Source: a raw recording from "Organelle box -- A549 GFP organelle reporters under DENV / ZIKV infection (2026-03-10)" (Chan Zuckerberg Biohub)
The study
Live A549 human lung adenocarcinoma cells, each well carrying one GFP-tagged marker (NPM1, H2BC21, ACTB, SLC3A2 or G3BP1), were imaged in 3D every 6 h on a spinning-disk confocal, in two uninfected wells, one with Dengue virus and one with Zika virus. The collection allows organelle markers and label-free cell appearance to be compared across conditions.

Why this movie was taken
It is one field of uninfected control well A4, a baseline for the infected wells; no virus was added. Left: GFP-tagged SLC3A2, a plasma membrane marker, as a maximum projection that may not span the whole cell depth (gamma 0.7, fixed contrast; the brightest parts can saturate). Right: label-free phase reconstructed from brightfield, one plane of the same field. Scale 0.353 µm per pixel. Only 4 frames, at 0, 6, 12 and 18 h after the first frame, so cells can move, divide or detach unseen between frames. No correction was made for bleaching, drift or focus. There is no nuclear or infection channel. The field was not chosen for what it shows and may be uneventful.

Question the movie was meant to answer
Without virus, do the number, shape and arrangement of the cells and the level and distribution of the SLC3A2 signal change over 18 h, and if so how?

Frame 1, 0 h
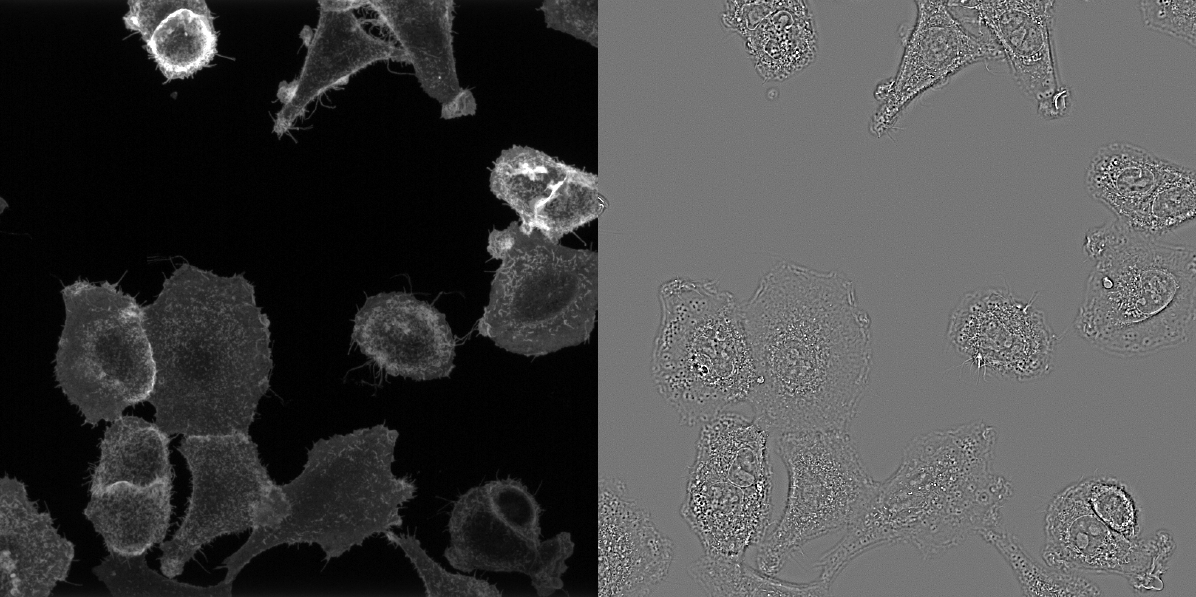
These are A549 cells, a lung carcinoma line of alveolar epithelial origin, growing at low density on an adhesive surface. GFP marks SLC3A2 (CD98 heavy chain), a single-pass glycoprotein that, in other work, carries amino acid transporters such as LAT1 and xCT to the plasma membrane and binds β-integrins, linking nutrient uptake to adhesion and growth (PMC10562705). With no virus added, the experiment asks how far growth, migration and membrane turnover alone alter the cells over 18 h.

At the start, roughly 20 to 23 cells, several cut by the field edge, live singly or in small groups and cover little more than a third of the substrate. They range from thin, widely spread cells to elongated and compact ones. SLC3A2 traces their whole surface: short, worm-like microvilli on the dorsal membrane, and long filopodia or retraction fibres at free edges, some reaching from the isolated cell toward its neighbour. The marker is strongest along several cell-cell contacts, where two membranes lie together, and in compact cells, probably because steep walls and crowded microvilli put more membrane into each optical section, though expression may also differ. Paired cells sharing a bright border could be recent daughters. One cell at the lower right holds a membrane-outlined oval. In phase the oval is filled with granular cytoplasm inside a steep edge, so it is probably a compact cell pressed against or partly overlapping its neighbour rather than a vacuole; partial engulfment cannot be excluded.

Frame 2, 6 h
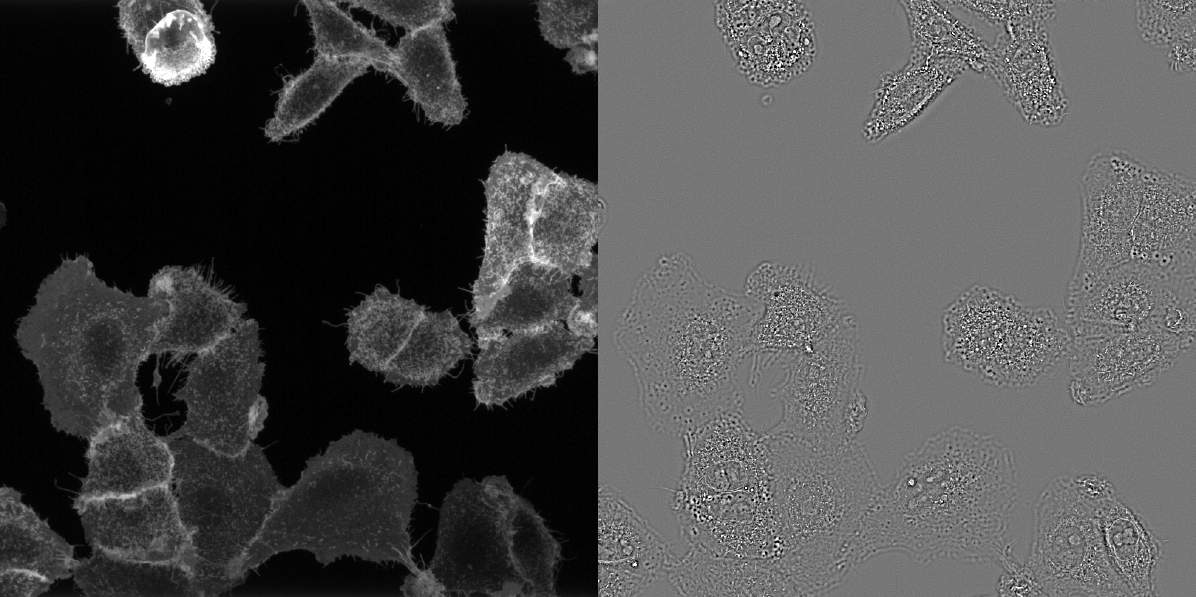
The population is proliferating. The isolated cell has almost certainly divided: where one cell sat at 0 h, two now share a straight SLC3A2-rich border, and the cells across the gap remain separate from them. The broad cell beside it and the large thin cell in the left group each appear to be replaced by two smaller cells, probably also by division, though mitosis fell between frames. More cell bodies in the upper cluster could be daughters or arrivals. Daughters stay close, so divisions enlarge groups rather than scatter them.

Division also loosens the left group. The thin cell's two successors cover less ground than it did, so a gap of about 330 µm² has opened beside them, crossed by thin fibres that probably mark where membrane pulled back.

The right-hand bright pair has nearly doubled its visible area, from about 760 to 1,400 µm² within the field. Its most intense patches have spread into a contact line and dense microvilli, yet its typical brightness is unchanged. Folded membrane unfolding explains the lost patches, whereas simple dilution of a fixed amount of marker would have dimmed the whole pair; because a maximum projection does not add up stacked membrane, total SLC3A2 cannot be read from this. The upper-left cell of the left group also flattened, and its bright rim faded. Older bright borders persist, so contacts are durable.

The enclosed oval is now a narrow cell beside its host, with its own nucleus and nucleoli, which rules out a vacuole.

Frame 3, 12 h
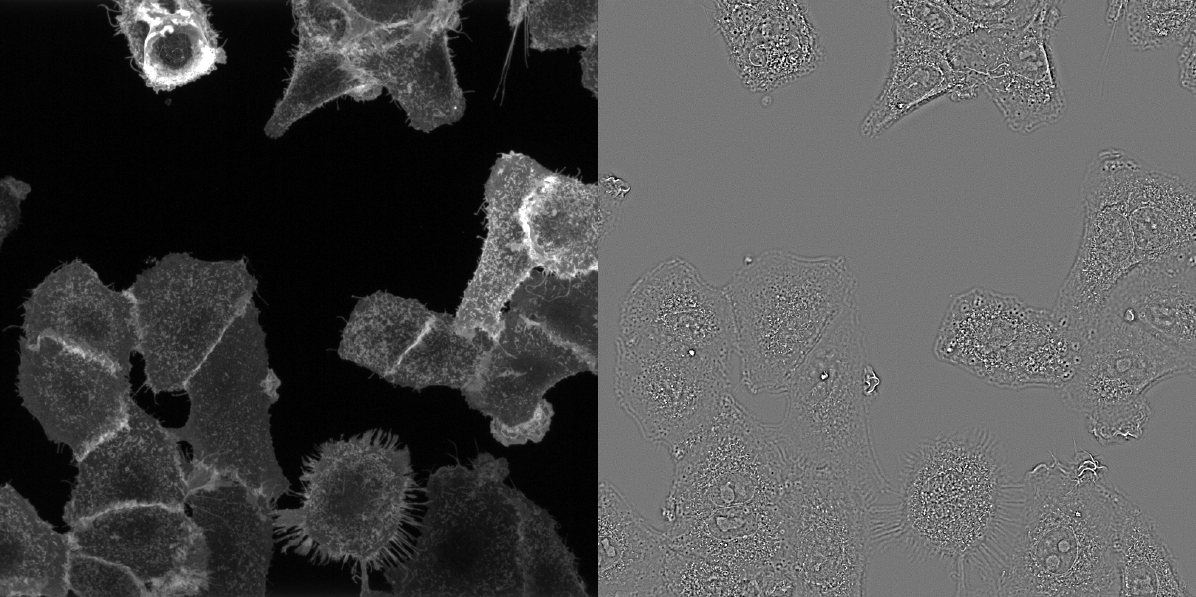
Growth continues, and separate groups now join. The broad cell of the left group has probably divided, since two smaller cells, each with its own nucleus and sharing an SLC3A2-rich border, occupy its footprint. The isolated cell's daughters keep their straight border, and one now meets the group beside it. That group helped close the gap: one of its bright cells elongated toward the pair. Another formed a ruffled lamella, probably driven by actin, facing free substrate. The gap inside the left group is shrinking as the thin cell's successors spread.

The broad cell near the lower edge has pulled inward, leaving radial retraction fibres that mark its old adhesions and spanning the gaps to neighbours. Early mitotic rounding is the favoured explanation: in phase its nuclear area is coarse and clumped without clear nucleoli, as condensing chromosomes could look, while neighbours keep distinct nucleoli. DNA is unlabelled and no spindle is visible, however, and in other cells a partial loss of adhesion also causes rounding with retraction fibres (PMC10165398). Its SLC3A2 signal rose by about half as it contracted, whereas the spreading cells of the left group dimmed slightly, so bleaching alone cannot explain the changes and membrane per projected area probably matters. The bright pair stays more than twice as bright as its neighbours even when spread, so expression may also differ.

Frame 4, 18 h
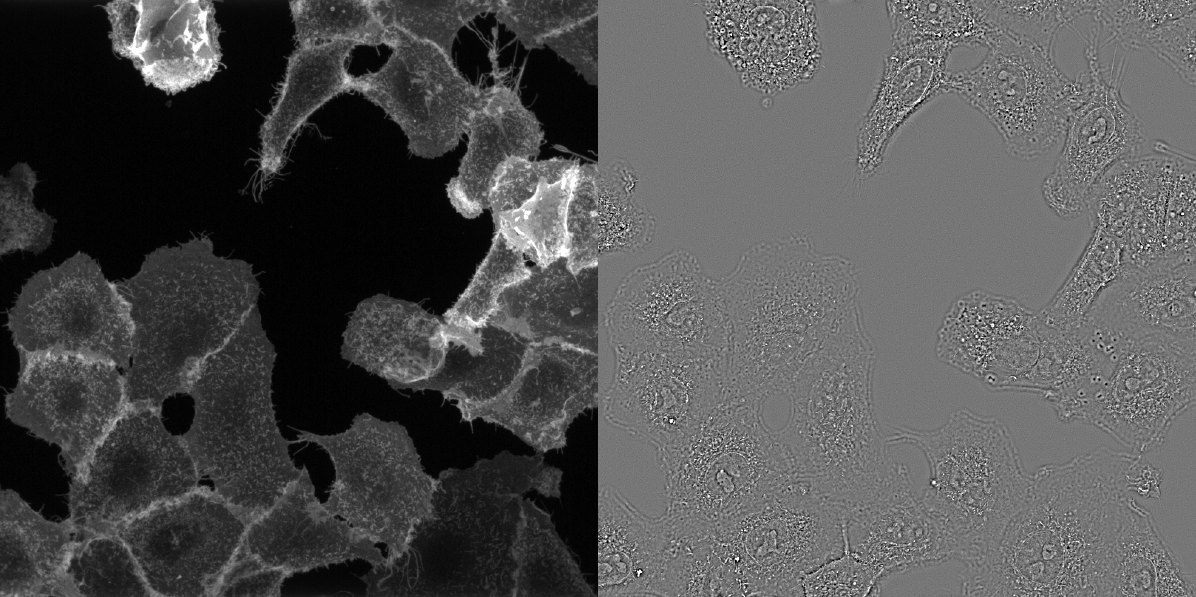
The cells are now mostly rearranging. A cell, probably arriving from the upper right, bridges the upper and right-hand groups; its ruffled, SLC3A2-rich tip and the fibres at its opposite end suggest migration toward the right-hand group. In the upper group, a gap has opened between two cells, leaving a narrow contact, while one has narrowed to a fibre-fringed tip.

The contracted cell's site holds a respread cell with few fibres. A neighbour beside it could be its daughter, fitting mitotic rounding, but it is dimmer and closer in signal to the thin cell that lay at the edge of the left group, so it could equally have moved from there. The respread cell stays brighter than it was before contracting, so shape alone does not set its signal.

Contacts are durable but not fixed: the isolated pair's straight border has bowed, with folded membrane beside it. Within the bright pair's area, at least four bright cells now lie where two were, with an intense, smooth sheet among them, probably overlapping membranes plus division or arrival. The gap in the left group has rounded to a smooth-edged hole of about 130 µm².

Over 18 h, this uninfected field became more crowded and connected, with cell cover rising from about 37 to 60%. SLC3A2 stayed at the surface. Its typical brightness over cell-covered area rose by about a fifth, mostly in the first 6 h, while individual cells changed in different directions and differences between neighbours persisted; bleaching therefore did not dominate.

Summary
A549 cells attach, spread, crawl and divide, and each division adds cells that usually stay joined to their neighbours. SLC3A2, which in other work supports amino acid transport and integrin signalling (PMC10562705), marks their surface, microvilli, fibres and contacts. At 0 h, small groups and single cells leave much substrate free. By 6 h, the isolated cell is almost certainly a pair sharing a straight border, and the large thin cell of the left group and the broad cell of the right-hand group also appear to have been replaced by two cells each; a gap opens in the left group. By 12 h, the left group has probably gained another division, the isolated pair has met the right-hand group, and a lower cell has contracted, leaving radial retraction fibres, probably as it entered mitosis. By 18 h, its site holds a respread cell, a migrating cell bridges the upper and right-hand groups, at least four bright cells lie where the right-hand bright pair was, and the gap within the left group has shrunk. Growth and migration together are thus building small islands towards a sheet, although no division was caught in progress. Contacts persist but bend and remodel as cells change shape.

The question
Partly answered. Cell number rises from roughly 20–23 to 30–33, counting cells cut by the edge, through probable divisions (0 to 6 h and 6 to 12 h, perhaps later) and arrivals (clearest at 18 h), and cell cover rises from about 37 to 60% of the field. Individual cells spread, contract or elongate, while groups enlarge and join (12 and 18 h). SLC3A2 remains mainly at the surface and becomes more extensive along contacts as these multiply. Its typical brightness over cell-covered area rises by about a fifth, mostly by 6 h, and two other uninfected fields rise similarly, so bleaching did not dominate. Individual cells differ: the right-hand bright pair loses its brightest patches by 6 h yet keeps the same typical brightness while nearly doubling its area, the contracting cell brightens by about half at 12 h and stays bright after respreading, and thin spreading cells dim slightly. True expression per cell remains unresolved, because projection depth, saturation and uncorrected bleaching or focus affect intensity. One field cannot establish the baseline for the whole well.

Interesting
1. The upper-left group, at least two cells cut by the field edge, stays compact and contains the brightest cell, whose signal forms a ring at 0 and 12 h and bright patches or sheets at 6 and 18 h. Phase shows more than one nuclear outline within this cell's area. Overlapping cells, a multinucleate cell or an engulfed cell could each explain this; confidence in any is low. Full z-stacks with nuclear and lysosomal dyes would distinguish them.

2. SLC3A2 differences between neighbours persist for 18 h, even when their shapes are similar. Heritable differences in tagged-protein expression are plausible, with moderate confidence, though thickness contributes. Lineage tracking with volume-normalised signal, plus sorting and regrowing bright and dim cells, would test this.

3. The gap inside the left group opens between 0 and 6 h as the thin cell is replaced by two, reaches about 330 µm² crossed by fibres, and narrows to a smooth-edged hole of about 130 µm² by 18 h. Shrinkage is clear, but the mechanism is not: crawling lamellae or a contractile actin ring, both known in other epithelia (PMC4510701), could close it. Minute-scale imaging of actin and myosin, with Rac or myosin inhibition, would separate these.

